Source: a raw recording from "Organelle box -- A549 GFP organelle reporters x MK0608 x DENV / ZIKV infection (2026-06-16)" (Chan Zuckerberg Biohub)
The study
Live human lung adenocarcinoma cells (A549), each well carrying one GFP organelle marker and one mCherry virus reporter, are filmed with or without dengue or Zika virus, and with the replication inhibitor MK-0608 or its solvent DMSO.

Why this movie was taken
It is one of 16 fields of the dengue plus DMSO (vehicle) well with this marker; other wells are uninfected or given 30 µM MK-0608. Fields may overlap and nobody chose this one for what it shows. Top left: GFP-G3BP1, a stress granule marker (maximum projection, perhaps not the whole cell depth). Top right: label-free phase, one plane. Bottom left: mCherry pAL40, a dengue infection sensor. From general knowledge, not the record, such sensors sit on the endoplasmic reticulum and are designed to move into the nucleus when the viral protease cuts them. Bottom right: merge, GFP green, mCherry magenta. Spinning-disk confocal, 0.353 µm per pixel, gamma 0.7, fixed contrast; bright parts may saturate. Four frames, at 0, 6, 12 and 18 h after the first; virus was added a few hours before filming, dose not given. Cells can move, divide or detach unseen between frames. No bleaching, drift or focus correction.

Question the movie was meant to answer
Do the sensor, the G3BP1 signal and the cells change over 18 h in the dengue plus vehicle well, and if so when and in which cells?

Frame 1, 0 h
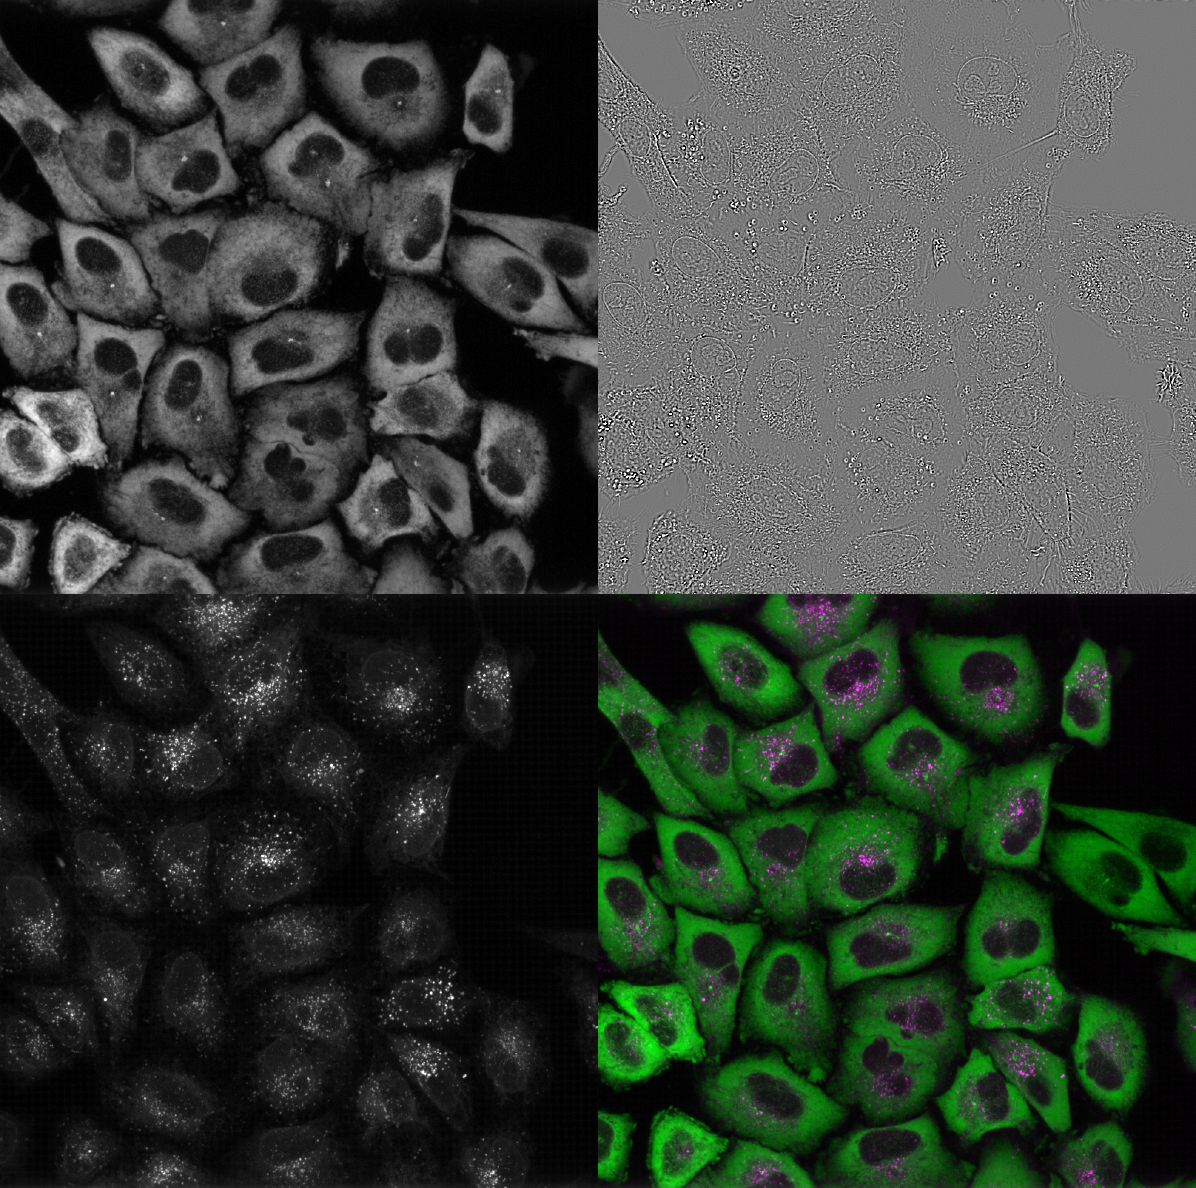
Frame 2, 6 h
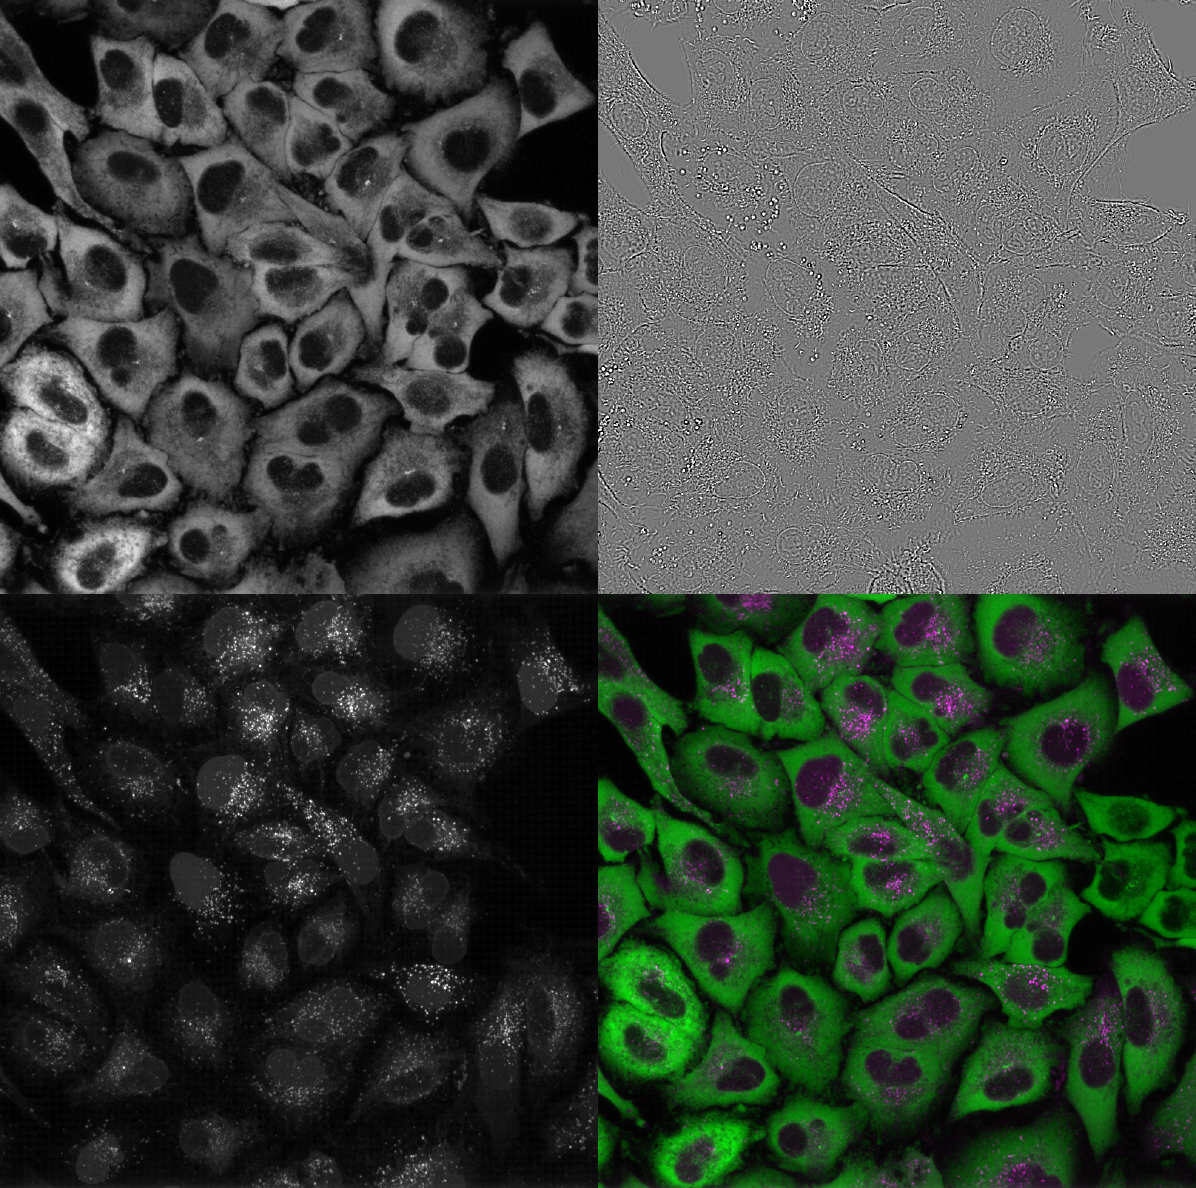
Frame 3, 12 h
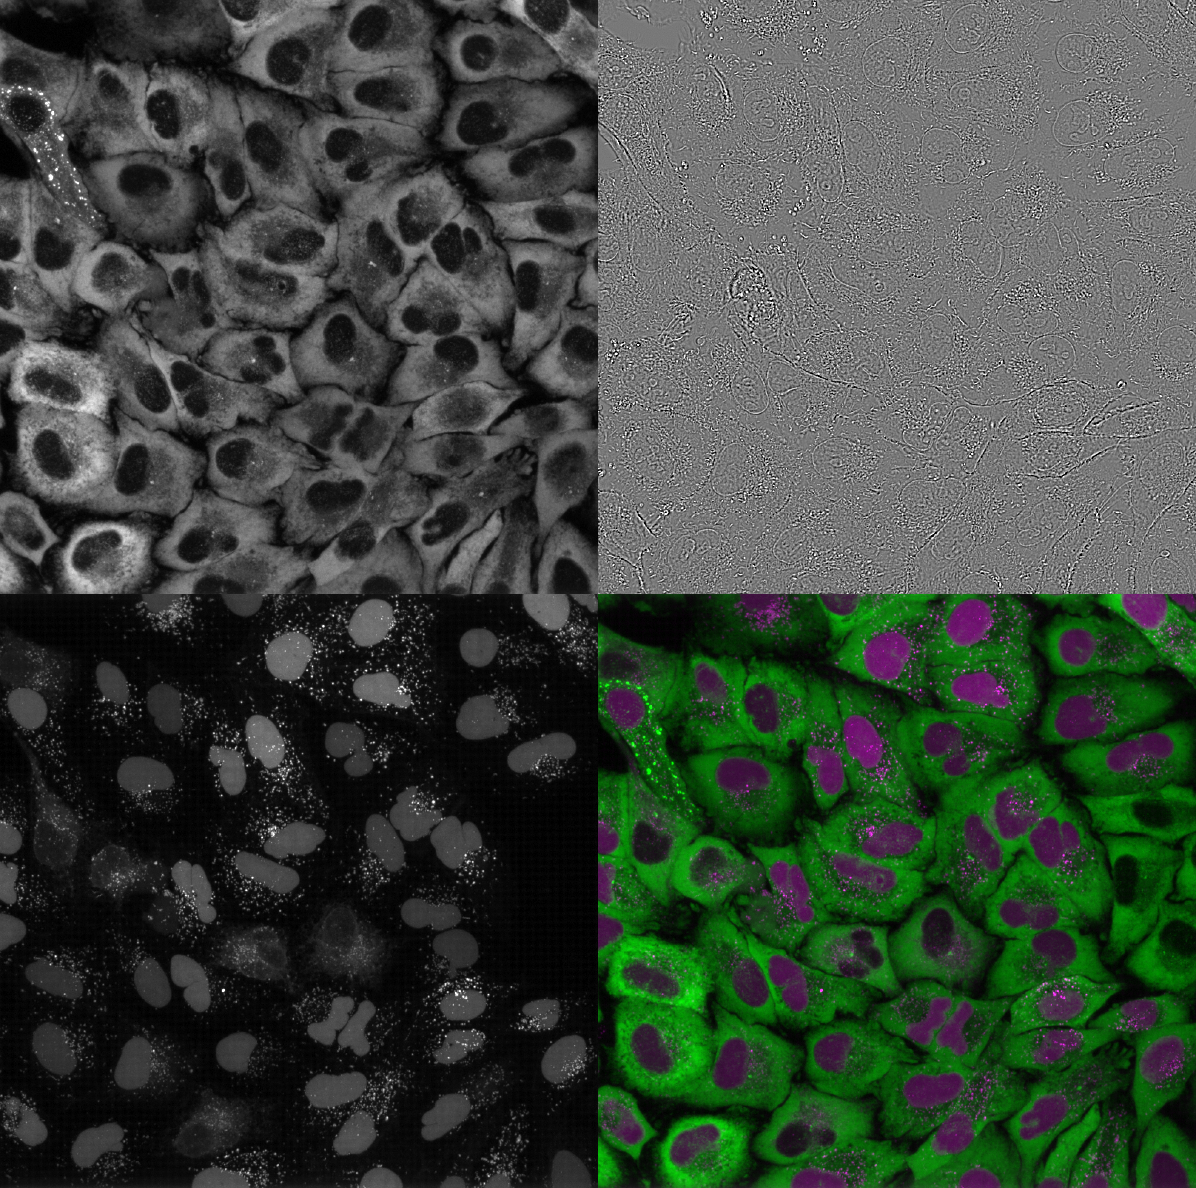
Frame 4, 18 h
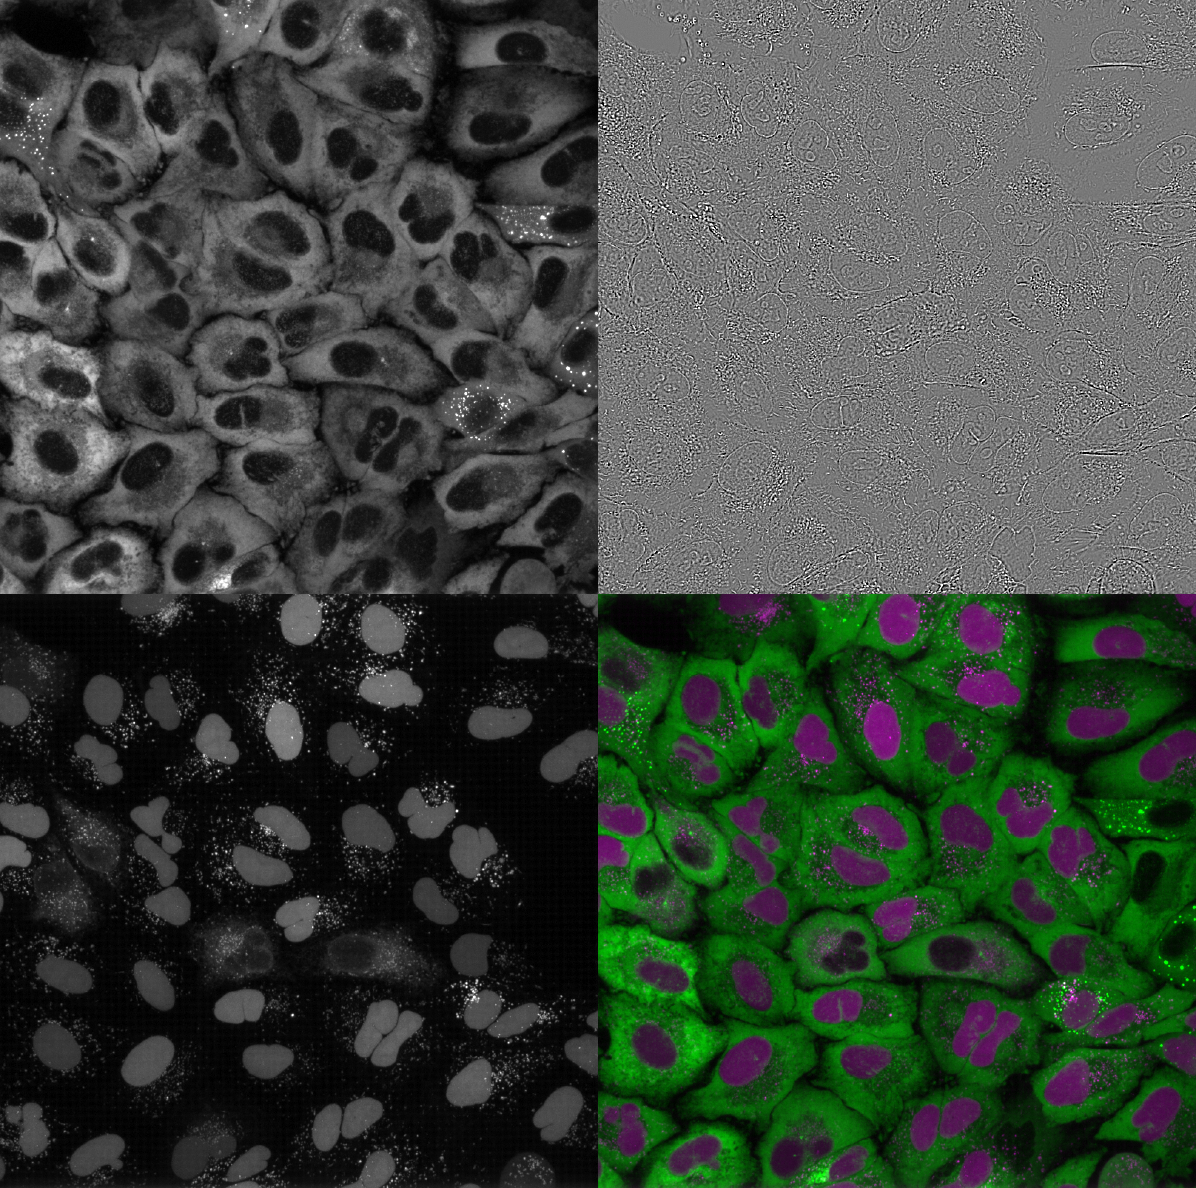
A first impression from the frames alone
Late, nearly all-or-none stress granule response in a minority of infected cells. Scattered G3BP1 granules appear in one cell at 12 h and about six at 18 h, while directly adjoining cells with filled nuclei remain diffuse. The response looks switch-like within a cell and does not spread as a patch. Cells in uninfected fields formed none, which links it to infection. Inference: either a stochastic PKR-type threshold or failure of viral suppression in a few cells. Granules shorter than 6 h could also be missed, so the fraction that ever forms them may be larger.

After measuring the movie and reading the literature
A few cells in dengue-treated wells form G3BP1 granules
In three filmed fields of a dengue-treated well, roughly one in ten lung cells with a switched-on infection sensor (10 of 110) had gathered a stress-granule protein into many small dots by the last frame, against none of 114 cells in two uninfected fields; a rare response like this was already reported for dengue, and its cause and exact granule type were not tested.

What would settle cause could not be run: there is one well per condition, no PKR or RNase L perturbation, no second granule marker and only four frames. What follows is therefore an association in six fields.

In the main field GFP-G3BP1 is diffuse in almost every cell at 0 and 6 h. At 12 h one left-edge cell holds about 50 bright dots; at 18 h it holds about 40, and some five other cells have joined it. Two other fields of the same well repeat this. Pooled, 10 of 110 cells with sensor-filled nuclei are strongly granular at 18 h, 7 of 91 at 12 h and 0 of 40 at 6 h, against 0 of 114 cells in two uninfected fields at 18 h. One MK-0608 field has 1 of 17.

Several measurements go against a simple link. Cells not scored as filled were granular at least as often, 7 of 33 at 18 h. Some are fragments of split cells, but two right-edge cells are real and carry no sensor; their strip lacked it from 0 h. Their infection is inferred. Intermediate counts (12 of 110) match strong ones (10 of 110), so 'all-or-none' is not shown. Granular cells can touch, as in C3_10. The detector flagged two unfilled objects in the drug field at 6 and 12 h. Granular filled cells had slightly more nuclear sensor in 5 of 6 comparisons, and more GFP in C3_10, so neither level is excluded as a contributor.

Could processing have made it? The maximum projection flattens depth and may hide or merge granules; gamma, saturation (132 saturated pixels in the last main frame) and video compression make size and brightness unreliable. But all fields share that processing, smooth neighbours sit in the same frame, and uninfected fields show none, so it is unlikely to have created the pattern. Sampling every 6 h can hide short episodes, so a fixed minority cannot be told from cells that cycle.

Even 'stress granule' is open. Wild-type A549 given poly(I:C) form G3BP1-positive RNase L-dependent bodies instead, and dengue-infected A549 frequently activate RNase L.

The finding is largely expected. Roth et al. state that dengue infection of Huh7 cells was earlier found to induce a few sporadically oscillating granules, though their own staining found none; about 10% of Zika-infected Huh7 cells have TIA-1 granules. The 2012 original could not be opened. What is left is a live A549 example beside an infection sensor.

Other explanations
1. Stochastic PKR-type threshold (the reader's): ~35%. For: most filled neighbours stay smooth (88/110 with 0-3 spots). Against: bimodality not shown; no PKR or eIF2alpha readout.
2. RNase L-dependent bodies rather than stress granules: ~45%. Needs RNase L loss or a second marker; untested.
3. Asynchronous, oscillating granules caught in ~10% of cells per frame: ~40%, not exclusive of 1 or 2. For: sporadic oscillating granules reported in DENV-infected Huh7, as cited in PMC5225315. Against: one left-edge cell granular at both 12 and 18 h, though loss and re-formation in between is possible.
4. GFP-G3BP1 level: ~15% as sole cause, may contribute. For: in C3_10 granular filled cells have more cytoplasmic GFP (12 h 0.207 v 0.093; 18 h 0.177 v 0.131). Against: equal in the main movie (0.215 v 0.205; 0.192 v 0.194), lower or equal in C3_5 (0.139 v 0.176; 0.164 v 0.163); bright uninfected cells stay diffuse.
5. Dying or crowded cells: ~10%. For: a vacuolated cell near the place of a formerly granular one in C3_5; debris gives spots in A3_4. Against: most granular cells are spread and intact; crowded uninfected fields have none.
6. Well effect: ~15%, cannot be excluded with one well per condition. For: granular sensor-negative cells. Against: one such cell in the separate drug-treated infected well.
7. Imaging artefact: <5%; see full report.

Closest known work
Nearest opened: PMC5225315 (Roth 2017). SAME: states that DENV infection of Huh7 cells was earlier found to induce 'few sporadically oscillating SGs'. DIFFERS: its own fixed eIF3B staining found no SGs in DENV-infected Huh7; other cell line; no infection sensor. Left as new: only a live A549 example beside a sensor, with rough counts.
PMC3873964 (Ruggieri 2012, cited there): not in the open collection, so not read.
PMC6613768 (opened): ~10% of ZIKV-infected Huh7 cells have TIA-1 foci at 24 h, 1-25% depending on marker. SAME: minority response. DIFFERS: Zika, fixed, Huh7.
PMC7008361 (opened): G3BP1-positive RNase L-dependent bodies in WT A549 after poly(I:C). SAME: cell line, marker. DIFFERS: synthetic dsRNA, no dengue.
PMC8177694 (opened): DENV-infected A549 activate RNase L in most, not all, cells. DIFFERS: passages read do not score G3BP1 foci.

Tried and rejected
A looser spot count flagged uninfected cells (up to 15 spots) and cell edges; replaced by a stricter contrast and interior criterion. An absolute-intensity threshold favoured GFP-bright cells. Both were dropped as unspecific; the strict criterion was chosen after seeing the images, not blind. Bleed-through was rejected as the general cause (sensor-negative granular cells). My earlier statement that sensor level does not predict granules was withdrawn: 5 of 6 comparisons lean the other way. Perinuclear GFP crescents at 18 h (C3_5, C3_10) were seen, not analysed.

